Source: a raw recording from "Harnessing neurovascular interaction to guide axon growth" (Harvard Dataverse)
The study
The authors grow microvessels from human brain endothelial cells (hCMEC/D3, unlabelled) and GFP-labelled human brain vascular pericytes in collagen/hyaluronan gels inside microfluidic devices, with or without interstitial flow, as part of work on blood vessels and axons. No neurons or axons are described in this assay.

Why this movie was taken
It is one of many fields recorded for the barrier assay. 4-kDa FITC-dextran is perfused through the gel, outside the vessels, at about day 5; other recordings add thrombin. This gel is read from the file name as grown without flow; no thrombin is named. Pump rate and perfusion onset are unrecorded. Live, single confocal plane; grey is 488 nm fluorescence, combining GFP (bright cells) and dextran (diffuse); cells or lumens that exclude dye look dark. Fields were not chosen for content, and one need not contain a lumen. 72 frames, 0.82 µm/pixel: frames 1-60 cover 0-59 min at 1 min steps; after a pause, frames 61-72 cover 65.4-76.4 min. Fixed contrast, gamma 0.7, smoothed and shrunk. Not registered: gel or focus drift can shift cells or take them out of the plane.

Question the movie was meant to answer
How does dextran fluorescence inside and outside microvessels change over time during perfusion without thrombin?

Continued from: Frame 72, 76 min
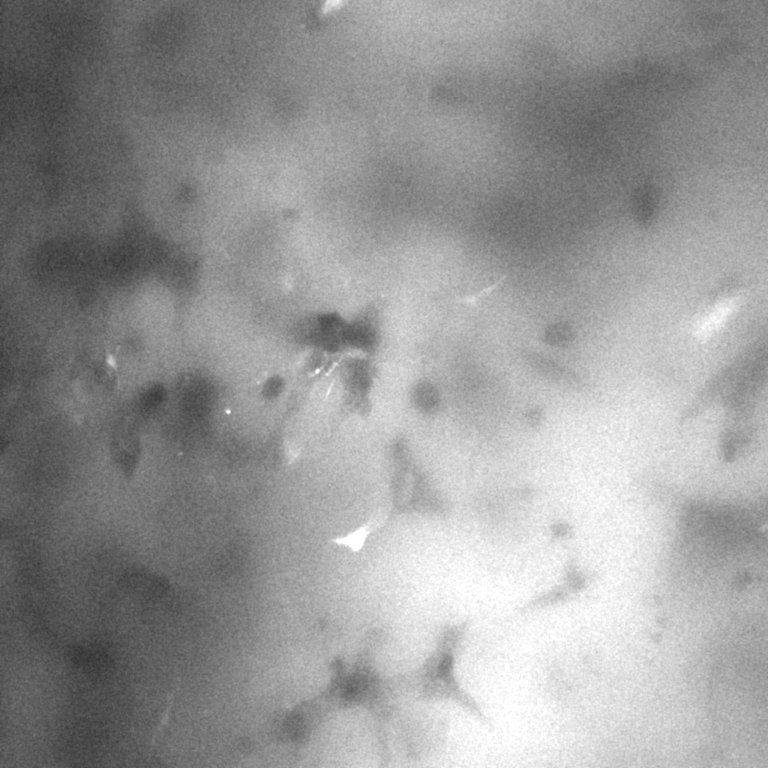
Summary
In this gel, 4-kDa dextran spreads through the porous matrix, while intact cell membranes should keep it out of cytoplasm. Unlabelled cells, probably endothelial, therefore show as dark shapes, and pericytes show by their own GFP. At 0 min the matrix was only weakly loaded. Its signal rose fastest at about 6–12 min, then slowed smoothly with a time constant near 20–24 min, without a sharp front. The lower-right gel ended brightest, but the dimmer left and top reached their own half-rise no later (about 13–16 min against 17 min), so dimness there is not late arrival. Loading was slow but still under way before the recording pause (the frame labelled 63 min is 59 min true time), stepped up by 2–6% across it, then held from 65 to 76 min. Tapered, branched and rounded dark cells kept their outlines throughout. Left-hand cells drifted outward by roughly 25 µm, central cells by about 8 µm and right-margin cells hardly at all, which fits gel deformation. Several pericyte processes faded slowly and progressively; none clearly came and went.

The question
The movie answers this partly. Outside vessels, dextran fluorescence rises and then levels off: compare true times 0, 21 and 48 min (labelled 0, 23 and 52) for loading, and 65, 74 and 76 min for the late plateau, which also holds in gel that is not near display white. The step across the pause is larger than the earlier slowing predicts, follows the pattern of dye loading, and recurs in another field with the same pause. Extra dye is therefore likelier than a uniform light change, but the cause is unrecorded and the plateau cannot be taken as equilibrium. Inside microvessels there is no answer. The nearest candidate is the triangular dark body, whose pale core, several micrometres wide, lies within darker borders; it brightened with the matrix without measurable delay and stayed near 85% of it. That fits gel caught between cells, a thin cell region or haze, and a quickly equilibrating space cannot be excluded. The dark bodies also brighten as the matrix fills, but haze from dye above and below could explain that. Their persistent contrast fits exclusion by cells and measures neither tight-junction sealing nor leakage. Barrier function without thrombin remains untested here.

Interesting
1. The gel stretches by about 5% across the field, carrying both cell types. The stretch slowed alongside dye loading, almost stopped by 59 min, then restarted after the pause, together with the dye step, and died down again. Other static fields checked moved much less. Perfusion pressure, swelling, handling or cell traction could drive this. I am fairly confident of the deformation, but not its cause. Embedded beads, with perfusion on or off and contractility blocked, would separate these.

2. The central pericytes' forked process fades steadily until almost lost, and the upper-right pericyte loses about four-fifths of its signal above the dye, while the left-hand one loses little and the right-margin one gains. Such opposite trends fit a slow, uneven depth change better than bleaching of the whole field, though local beading or retraction remains possible. The lower bright pericyte is too close to display white to judge. Z-stacks with a viability dye and an unperfused control would test it.

3. The lower bright pericyte keeps a process pointing to the triangular dark cell throughout, and their separation changes by only 1–2 µm, perhaps a stable pericyte–endothelial contact. Persistence is fairly clear, but contact and cell identity are uncertain. Three-dimensional imaging with CD31, N-cadherin and basement-membrane staining would test it, and would show whether the pale core is a lumen and whether nearby branched cells join into a vessel.

